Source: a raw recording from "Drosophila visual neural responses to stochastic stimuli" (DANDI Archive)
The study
The authors alter ion channel expression in single cell types of the fly motion-detection circuit, image the optic lobe of living flies by two-photon microscopy during visual stimuli, and ask how input timing relates to speed tuning. T4 (light edges) and T5 (dark edges) are the direction-selective cells.

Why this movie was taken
It is one of many recordings, from a female fly labelled T4T5_GC6f_TNT; by its label, a genetic control carrying a tetanus toxin transgene with no target cell type. T4 and T5 express GCaMP6f, brighter as calcium rises (excitation 930 nm). Left: fluorescence, fixed contrast. Right: dF/F against each pixel's 25th percentile in this clip, black -57.4%, white +500.3%, dim pixels damped. The clip covers 0 to 59.69 s, the first 780 of 12762 raw frames, 4 averaged per frame (about 0.31 s each, assuming 13 Hz; the series header says 3 Hz). Smoothed 1 px, enlarged 2x. Stored frames appear already motion-corrected, so black margins and jumps can occur; bleaching is uncorrected. Stripes or uniform flicker are probably stray stimulus light. Stimulus content and times, scale and orientation are not recorded. The clip may be uneventful.

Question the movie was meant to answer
Does calcium in T4 and T5 neurons of this control fly change during the session, and if so where and when?

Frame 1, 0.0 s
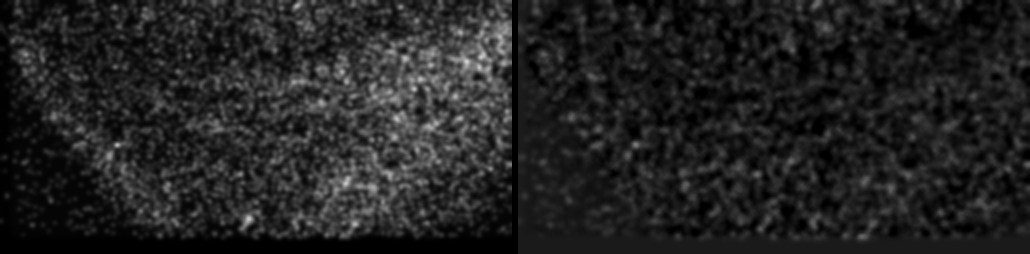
T4 and T5 are the fly's first direction-selective neurons, and their GCaMP6f reports calcium across a patch of optic lobe. From other work, T4 dendrites in the medulla compare light-edge signals from Mi1, Tm3, Mi4, Mi9 and CT1, while T5 dendrites in the lobula compare dark-edge signals from Tm1, Tm2, Tm4, Tm9 and CT1. Inputs offset in space and time let motion in the preferred direction depolarise each cell and admit calcium, including in axon terminals sorted by direction into four lobula plate layers. Tetanus toxin would block release by cleaving synaptobrevin, but here it has no target cell type, so these inputs should transmit normally. The recording asks how an intact circuit drives T4 and T5 before input channel expression is altered elsewhere in the study.

At this moment the neurons look near baseline: dF/F is low and speckled, with no terminal cluster or layer standing out. Resting fluorescence is strongest in a broad neuropil region on one side, with a thinner labelled band along the opposite tissue margin; these are probably packed T4/T5 processes, though I cannot assign layers. The grain is largely photon noise, so single bright specks are not evidence of active cells, and weak responses could be hidden.

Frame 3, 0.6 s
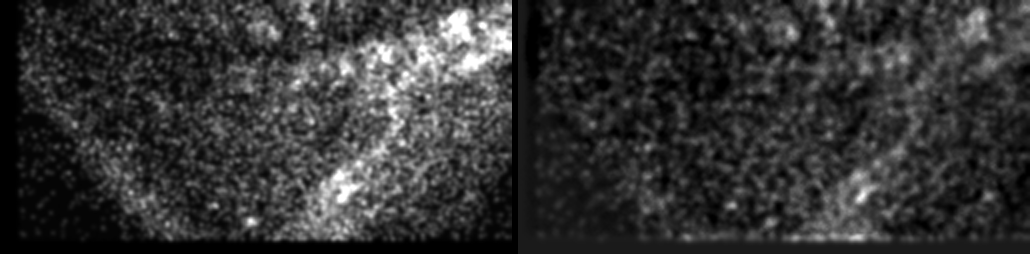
Calcium probably rises across much of the T4/T5 population within the first 0.6 s, because label already in view brightens together. Net of stray light outside the tissue, which stays nearly flat, the band's upper arm more than doubles, the hazy neuropil brightens by about a third, and the opposite tissue margin brightens modestly. Depolarisation opening voltage-gated calcium channels could do this within a few hundred milliseconds. The cause is not recorded; the start of scanning or of a visual stimulus are guesses.

The sudden sharpness has another source. At 0.3 s the band is bright but blurred, and by 0.6 s its lower arm is a crisp, clustered line joining the upper arm. The field border shifts over the same interval, so the brain is also moving slightly and changing how sharply processes are imaged. Movement can redistribute light into sharper shapes, but a general gain in band and haze together fits calcium better. One sharp frame does not make a sustained response.

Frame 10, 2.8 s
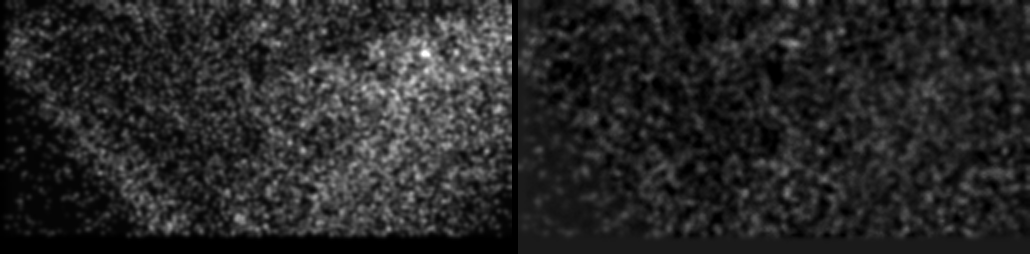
The early rise in T4/T5 fluorescence now decays, as expected if calcium is cleared after a brief excitation. The band's upper arm stays high at 0.9 s and then falls over about two seconds, losing most of its gain by 2.8 s, while the haze dims along a similar course. That gradual, shared fall suits calcium clearance with GCaMP6f following it, possibly prolonged by weak continuing drive.

Faster changes ride on the decay. The lower arm is a sharp line at 0.6 s, blurred at 0.9 s, clear at 1.5 s, nearly lost at 1.8 s and back at 2.5 s. Calcium in fixed terminals should not switch off and on this way when the haze around them does not, so slight brain movement or blur within a frame probably controls its sharpness. The forked band returns along the same course, which argues against a lasting change of depth. A response to a visual feature cannot be named without stimulus times.

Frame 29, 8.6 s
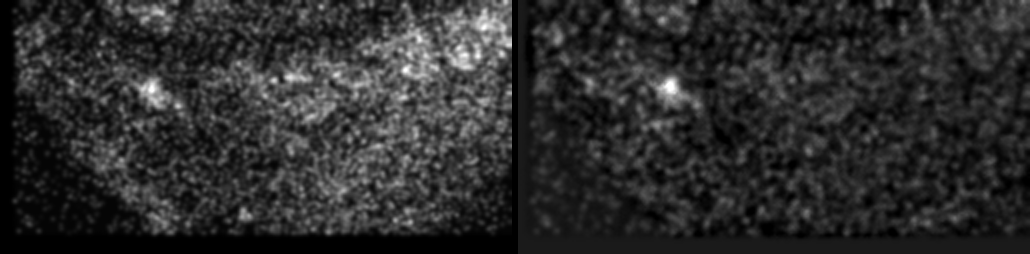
After several seconds near baseline, T4/T5 processes between the band and the opposite margin begin to fill with calcium. From 2.8 to 8.0 s the bundle there is only a faint streak at its resting level. It first brightens at 8.3 s, and by 8.6 s its end nearer the margin is a compact bright profile with a short tail. Most of the bundle's deeper half is still quiet, so excitation seems to begin at one end.

The structure was already present at rest, and the fixed spot near the field's edge and the tissue margin keep their places, so the plane need not have changed. A small change in depth could still alter the profile's outline. The band's upper arm also gains about half over its resting level from 7.4 to 8.6 s, a rise the wide dF/F display scale makes look slight. Stray light outside the tissue is only beginning to increase, hinting that a visual change has started.

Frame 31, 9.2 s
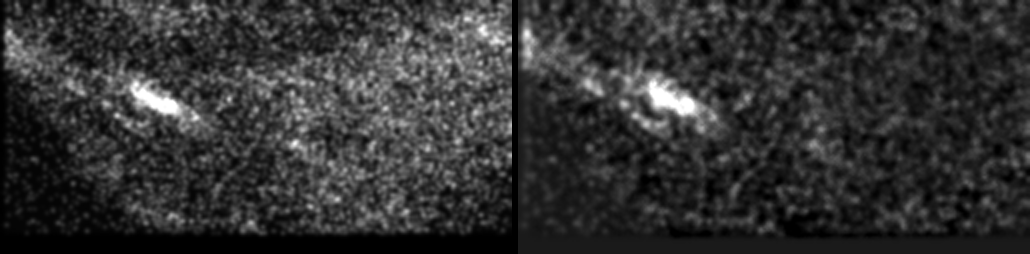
Calcium is now rising strongly along the bundle of T4/T5 processes, probably as synaptic input recruits more of them. The compact profile pauses at 8.9 s, spreading into two patches along a slanted line, and by 9.2 s most of the bundle is a dense streak, over twice as bright above its surroundings as at 8.6 s. Its middle has joined the end nearer the margin, while its deeper end is only starting to rise.

The label where the margin meets the field's edge about doubles over the same interval, so these processes may share the drive. Meanwhile the band's upper arm dims a little, showing that excitation is local. The bundle stays in the same place relative to the band and margin once sideways shifts are allowed for, which favours calcium entry over a new slice. Curved fine processes and a thin fibre beside it are visible in this frame only weakly, and slight movement may contribute to them. A bundle is a better description than the single cell body I considered earlier.

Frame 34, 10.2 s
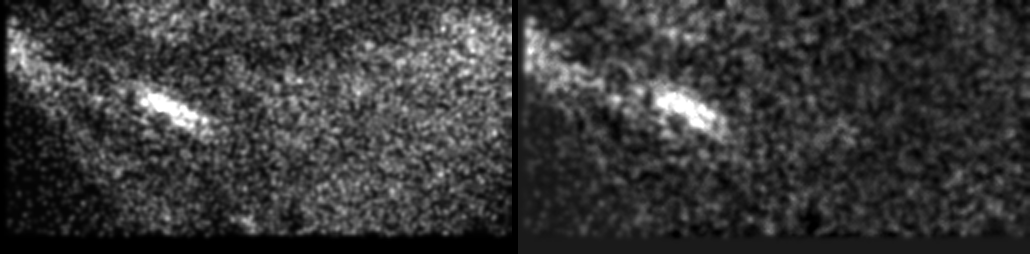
Calcium stays high in the bundle of T4/T5 processes for about a second, and excitation reaches its full length. The end nearer the margin and the middle are already bright at 9.5 s, while the deeper end roughly doubles between 9.2 and 9.8 s and is still high at 10.2 s. This spread away from the margin could reflect a visual edge crossing neighbouring columns, since the optic lobe is retinotopic (PMC5582866), though delays between inputs or cells could look similar.

Label where the margin meets the field's edge peaks at 10.2 s, and a patch at the nearby field edge brightens with it, so several local groups share the episode. The hazy main neuropil stays near its resting level, arguing against a change in overall gain. Fine processes beside the bundle come and go between frames, probably through slight movement and photon noise. The bundle itself is clipped by the display, so its true peak may be higher. Stray stimulus light is beginning to rise.

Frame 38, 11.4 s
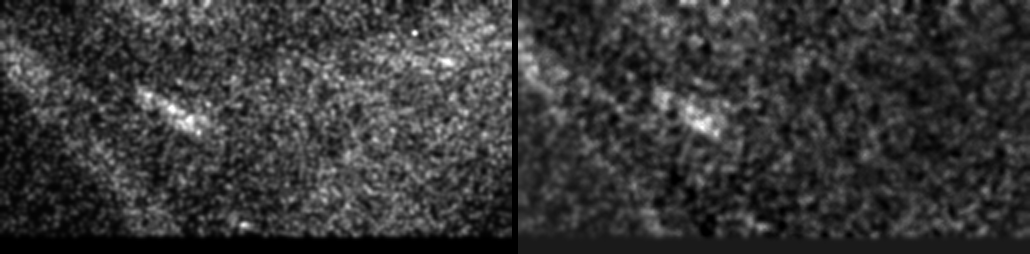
The bundle of T4/T5 processes is losing its signal, probably because calcium entry has slowed and GCaMP6f is reporting its clearance. It stays bright through 10.8 s, then falls to about half its 10.8 s level by 11.4 s. The fade is ordered: the end nearer the margin, first to light up, drops at 11.1 s, while the deeper end stays relatively bright through 11.4 s. Activity therefore starts and ends earlier near the margin, as expected if excitation passes along the bundle. A uniform loss of focus would dim both ends together.

The label where margin meets field edge also declines from its 10.2 s peak, whereas the main band remains near its earlier level. Small changes in clumping and the shifting border show that the brain is not perfectly still, but the bundle keeps its place. Stray light outside the tissue is still rising, so the fade is not simply the stimulus light going out. This is therefore a credible local calcium transient, without a known visual trigger.

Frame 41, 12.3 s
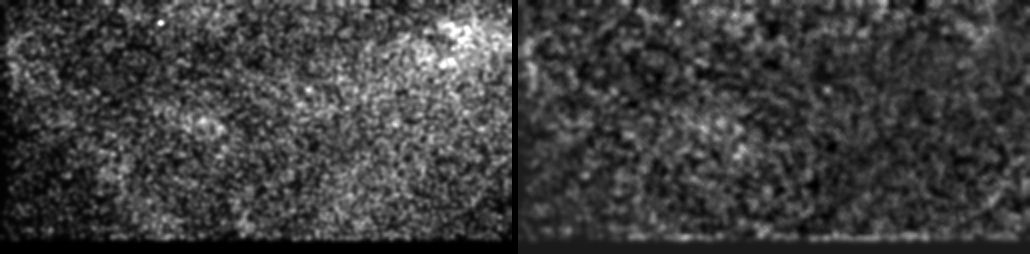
Excitation appears to pass from the bundle to another group of T4/T5 processes in the band's upper arm. The bundle falls to about a fifth of its peak by 12.3 s, and its last signal is at the deeper end, continuing the order in which it lit and faded. As it fades, the upper arm brightens by 11.7 s, forms a compact cluster at 12.0 s and spreads into several bright clumps by 12.3 s. Net of stray light, the arm gains nearly half over its 11.4 s level.

The gain looks small in dF/F because the display spans more than fivefold changes. These groups could occupy different retinotopic positions or prefer different features, so one visual event could reach them in turn; that is a guess. Slight movement still changes how crisply the clumps appear, but the margin and fixed spot remain in view, so exchanging slices is not needed to explain both signals. Stray light continues to rise across the whole field and lifts the background of this change panel.

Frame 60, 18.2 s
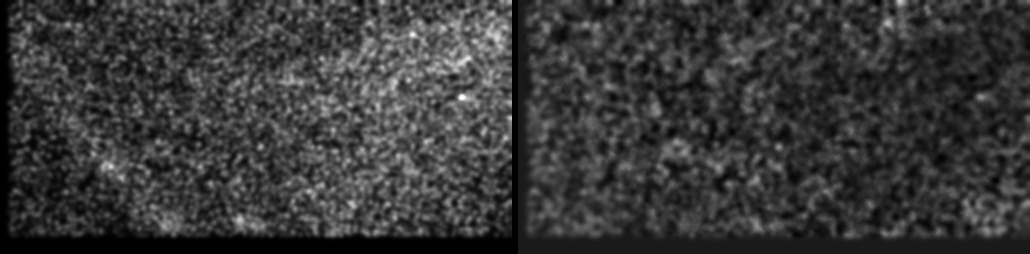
The T4/T5 bundle returns to rest while the band's upper arm shows a second local calcium rise. The arm remains bright through 12.9 s, falls by about 15 s, then gathers into a compact cluster and climbs again at 16.3 to 16.6 s. By 17.5 s it is back near its resting level. The second rise overlaps the group active near 12.3 s, although its brightest part lies elsewhere, so the two events need not involve exactly the same cells.

Stray light outside the tissue reaches a plateau from about 12.6 s and stays high. The bundle nevertheless goes quiet, so these neurons do not simply follow steady light. T4 and T5 are built to detect moving brightness changes, and a brief event followed by silence suits such cells. The plateau also lifts dF/F over tissue and empty space alike, including at the margin, which is not neural activity. Brain movement changes the cluster's sharpness, but its rise and fall over a second are in place. Its visual trigger is unknown.

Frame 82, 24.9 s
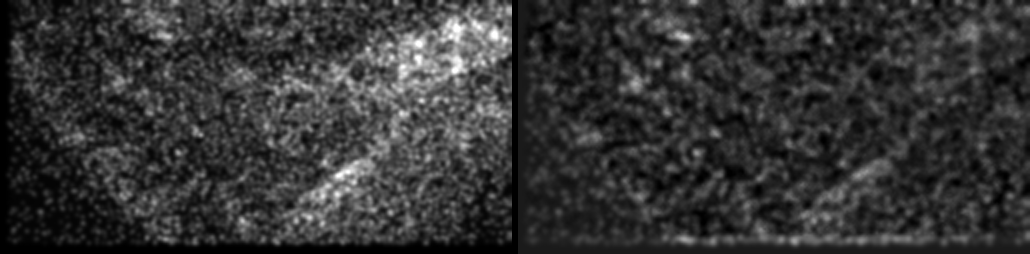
After a quiet spell, T4/T5 processes in both arms of the main band probably begin a new calcium rise. The upper arm is near rest at 18.5 to 20 s, brightens slightly near 21 s and then climbs from 22.5 s, reaching by 24.9 s a level close to its peak near 12 s. The lower arm emerges at 23.7 s as a thin slanted line, several times brighter above its surroundings than before. These may be separate groups of dendrites or terminals, but I cannot assign them to a layer.

Stray light outside the tissue is falling through the same interval, so the gain is not added light. Neurons driven by darkening, such as T5, are one possibility, though pattern motion could equally coincide with the dimming. The lower arm weakens at 24.3 to 24.6 s and is sharp again at 24.9 s, faster than the upper arm changes. Slight movement in or out of focus probably causes that flicker, while the slower rise across the fork fits calcium.

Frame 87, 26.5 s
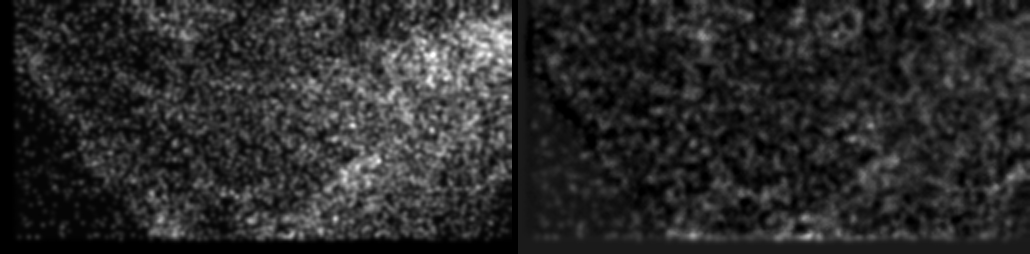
Calcium probably stays raised in both arms of the T4/T5 band for another second and a half, while small brain movements keep changing how sharply the lower arm is seen. The upper arm remains over half as bright again as in its quiet state through 26.5 s. The lower arm sharpens into a thin, nearly continuous line at 25.2 s, dims at 25.5 to 25.8 s, returns strongly at 26.2 s and is a short remnant by 26.5 s.

GCaMP6f can rise in 0.3 s, but repeated halving and recovery of a line without matching swings in the haze more likely reflects axial movement or blur. The line comes back on the same course, as expected for a narrow layer of processes or a fibre bundle rather than a procession of new structures. Its envelope is nevertheless well above rest. Stray light continues to fall to its low level, so added light cannot produce this signal. An association with dimming is suggestive, but one such event cannot establish darkness-driven responses in T5.

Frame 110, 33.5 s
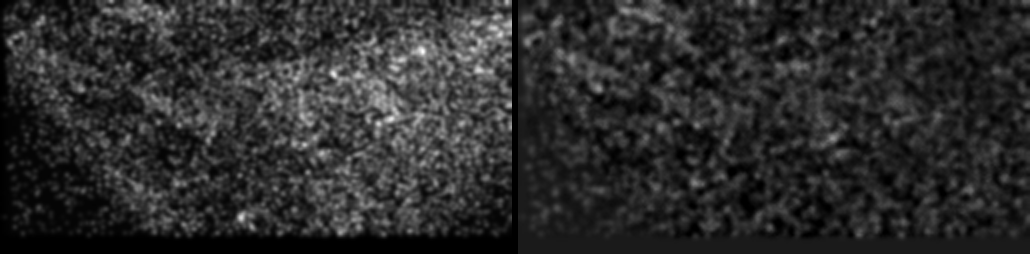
The T4/T5 population returns to rest, then the bundle just begins to brighten again. The lower arm fades first and the upper arm loses most of its gain by 27.4 s, settling near its lowest level from about 28.6 to 32.3 s. Stray light outside the tissue is low and flat through this quiet period, so the neurons are probably receiving little effective visual drive, although weak activity could hide in photon noise.

A small labelled spot at the field's edge stays in one place and has been present since the start. With the margin and faint resting outlines of the bundle and fork, it shows that much the same plane remains in view when activity is low. Haze therefore need not mean that the brain has moved away.

Stray light begins to rise near 33 s. By 33.5 s the bundle lifts about twofold above its resting contrast, and label near the margin brightens too. The place and association with increasing light match its first event, making a renewed calcium response plausible, but its onset is still weak.

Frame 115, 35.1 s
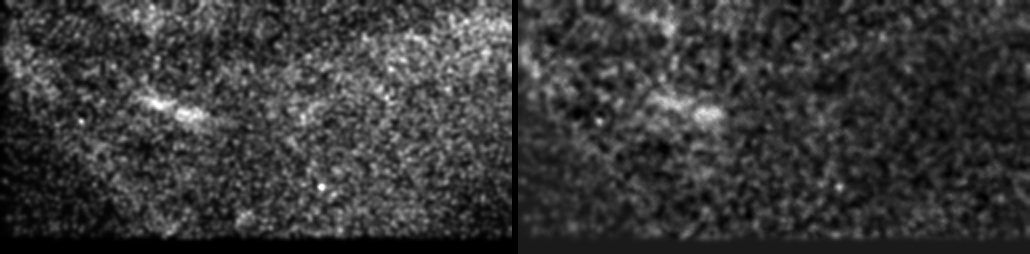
The bundle of T4/T5 processes repeats its calcium rise as stray stimulus light increases, about 25 s after its first appearance. It stands out at 33.8 s, keeps a raised signal through 34.8 s and brightens further at 35.1 s, reaching roughly half its earlier peak. At first its end nearer the margin is brightest. By 35.1 s the deeper end has overtaken it, forming the second of two elongated clumps. The same direction of spread occurred before, as if a visual feature or wave of input reaches the processes in order.

Label where the margin meets the field's edge and a nearby edge patch rise with it, as they did in the first event. This supports shared drive to these groups, not proof of one continuous tract. Resting landmarks and the margin stay in place, so depth movement is not the simplest account, although frame-to-frame reshaping may include some. The main band's upper arm gains only modestly. Repetition at rising light now favours a visually linked response, with stimulus content still unknown.

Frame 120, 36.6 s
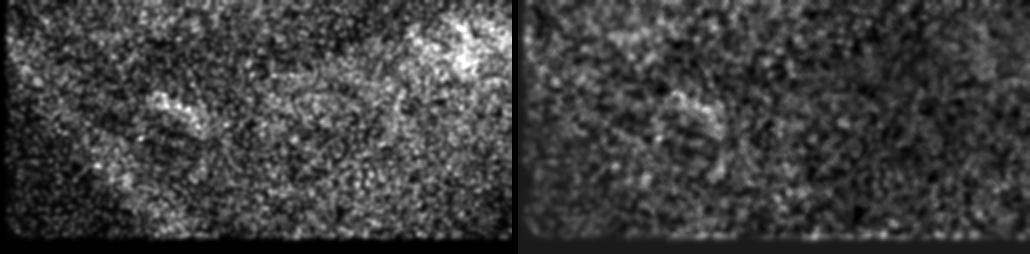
Activity again passes from the T4/T5 bundle to the band's upper arm, repeating the order seen near 12 s. The bundle remains high through 35.7 s, with its deeper end dominant, and then declines slowly; at 36.6 s it is still well above rest, as a curved strand. Meanwhile the upper arm grows from a small bright patch at 35.7 s to a compact cluster by 36.3 s and a broader clump by 36.6 s, over two-fifths brighter than at 35.7 s net of stray light.

This cluster occupies nearly the same part of the arm as the one at 12.3 s. Two groups responding in the same order, on the same anatomy and while light is rising fit a repeated sensory sequence. A visual edge reaching two parts of a retinotopic map is one possible cause. A repeated stimulus-evoked movement remains possible, but the margin and resting label do not exchange for another plane. Sharpness still varies between frames, and the arm's rise looks weak only because the dF/F scale is so wide.

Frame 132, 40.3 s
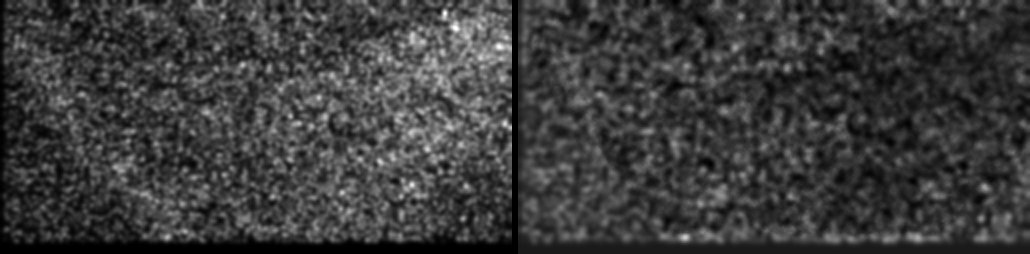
Calcium subsides in the T4/T5 bundle and then, more slowly, in the band's upper arm. The bundle loses half its remaining signal by 36.9 s and is near rest by 37.5 s, in keeping with GCaMP6f clearance once input ends. The upper arm remains about half as bright again as at rest through 37.8 s, flickers between 38.2 and 38.8 s, and falls close to baseline by 40.3 s.

A prolonged or repeated input would explain this slower fade better than one brief burst. The single-frame recovery at 38.5 s could be a small calcium rise or a sharper view as the brain moves, and cannot be assigned on its own. Stray light continues to increase while the neural signals fall, so these processes do not simply report brightness. That light also makes the change panel look raised even outside the tissue and alters the apparent contrast of the margin. The margin's faint line is therefore weak evidence for a new depth.

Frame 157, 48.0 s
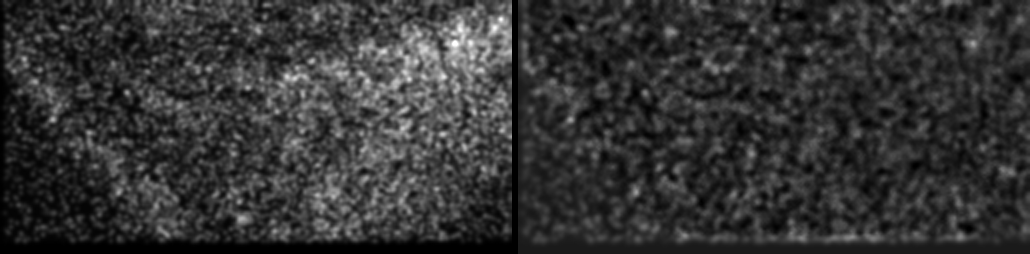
The T4/T5 population is quiet during the long bright period, then the band's upper arm begins a modest calcium rise as stimulus light fades. Net of stray light, the arm stays at its resting level from about 41 to 46 s. The clumps and short strand at 44.3 s bring no lasting increase, so a briefly sharper view explains them better than activity. The bundle also rests, again showing that steady light alone does not hold these neurons active.

Stray light begins to fall near 45 s and has roughly halved by 48.0 s. From 46.8 s the upper arm brightens as the background dims, and by 48.0 s it is about 40% above rest. A similar arm rise accompanied falling light near 23 s, though the lower-arm line does not return with it here. Darkening could drive part of this response, but pattern motion is unrecorded. The area outside the margin darkens because stray light is declining; that change need not reveal another depth. The small spot remains in place.

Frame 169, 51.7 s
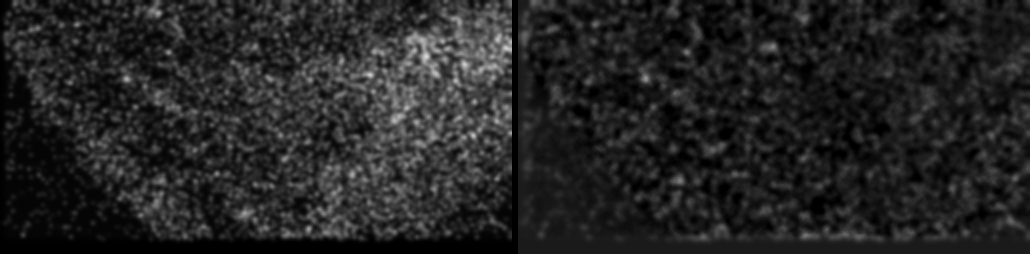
Two small groups of T4/T5 processes probably become active while stimulus light is falling. A branched strand at the upper arm's inner end is bright at 48.3 to 48.6 s. A patch at the field's edge, between margin and band, then rises abruptly: it doubles between 48.3 and 48.9 s, declines over about two seconds and is near rest by 51.7 s. That fast rise and slower fall fit calcium entry followed by clearance, and the patch lies near the edge group that brightened with the bundle at 10 and 35 s.

Its change from patch to hooked strand shows that movement also matters, especially because it lies at the field border. Sideways shifts could bring more or less of it into view. The upper arm's broader rise declines over the same interval, while the lower arm and bundle remain near rest.

Stray light falls to its low level by about 50.5 s, making the outside area darker and the tissue margin clearer. This is a lighting change, not independent evidence of a new plane. The fixed spot persists, supporting a largely steady view.

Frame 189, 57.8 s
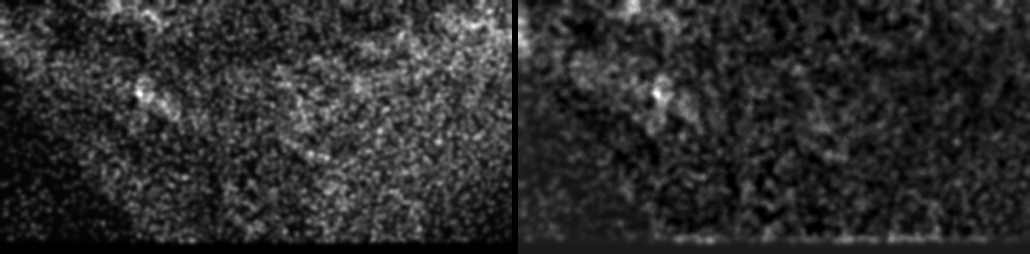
After about five quiet seconds, the bundle of T4/T5 processes begins a third calcium rise. Through 56.9 s its signal and the main band stay near rest while stray light outside the tissue is low. The bundle starts to brighten by 57.5 s as that light increases, and by 57.8 s is a compact profile with a slanted tail, brightest toward the margin. This is about 24 s after the weak onset at 33.5 s, and follows the same beginning as at 8.6 s.

Label where the margin meets the field's edge and the nearby edge patch start to rise too. The main band shows no comparable gain, so drive is selective rather than shared by all labelled neurons. The fixed spot is blurred in this frame, showing some movement, but the bundle brightens where its faint resting streak already lay. Three rises at one place, each with increasing stray light, now favour a repeated visually linked response over a chance change of depth. Stimulus-evoked brain movement still cannot be fully excluded.

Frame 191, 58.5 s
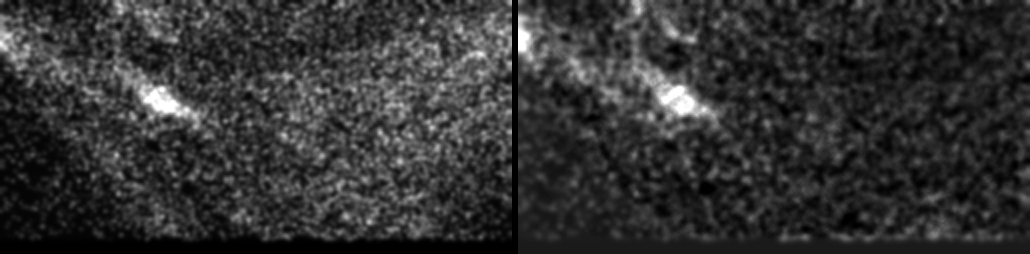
Calcium climbs steeply in the T4/T5 bundle as excitation again begins near the margin and spreads deeper. The bundle's contrast with its surroundings more than doubles from 57.8 to 58.5 s. Its end nearer the margin surges first, becoming a dense clump at 58.2 s; the middle and deeper end then brighten by 58.5 s, drawing it into a tapering streak. This is the order seen near 9 and 34 s, so the movement of its bright centre is better explained by sequential activity than by a clump physically sliding along the bundle.

Inputs arriving from successive points in visual space, or cells with different delays, could create that sequence. Label where the margin meets the field's edge rises with it, suggesting shared drive. A parallel thin strand is clear only at 58.2 s, when slight movement may sharpen it. The fixed spot, blurred at 57.8 s, is visible again at 58.2 s, so its loss did not mark a lasting depth change. The main band stays near rest, keeping the response local.

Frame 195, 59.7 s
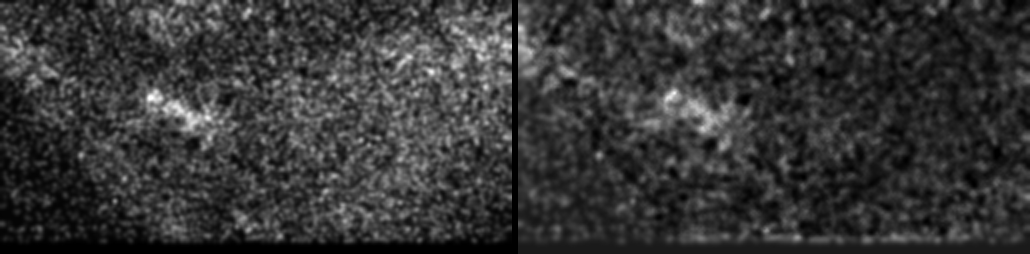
The T4/T5 bundle reaches the peak of its third calcium event and begins to recover as the clip ends. It lengthens into two joined clumps by 58.8 s, peaks at 59.1 s, and falls to about three-fifths of that by 59.7 s. The end nearer the margin weakens first, while the deeper end is brightest at 59.1 s and remains raised at the last frame. That ordered fall resembles the first event and suits calcium clearing after sequential input. The clip stops before recovery is complete.

Label where margin meets field edge peaks at 58.8 s and then declines, sharply in the final frame. The border still shifts, so movement may add to that last drop. Stray light keeps rising as both signals fall, and the main band remains near rest.

Over this minute, calcium most likely changed repeatedly in local groups: the bundle rose three times as stimulus light increased, while upper-arm groups rose at other phases. No single visual feature can be named, and a calcium-insensitive marker would be needed to exclude smaller linked movements.

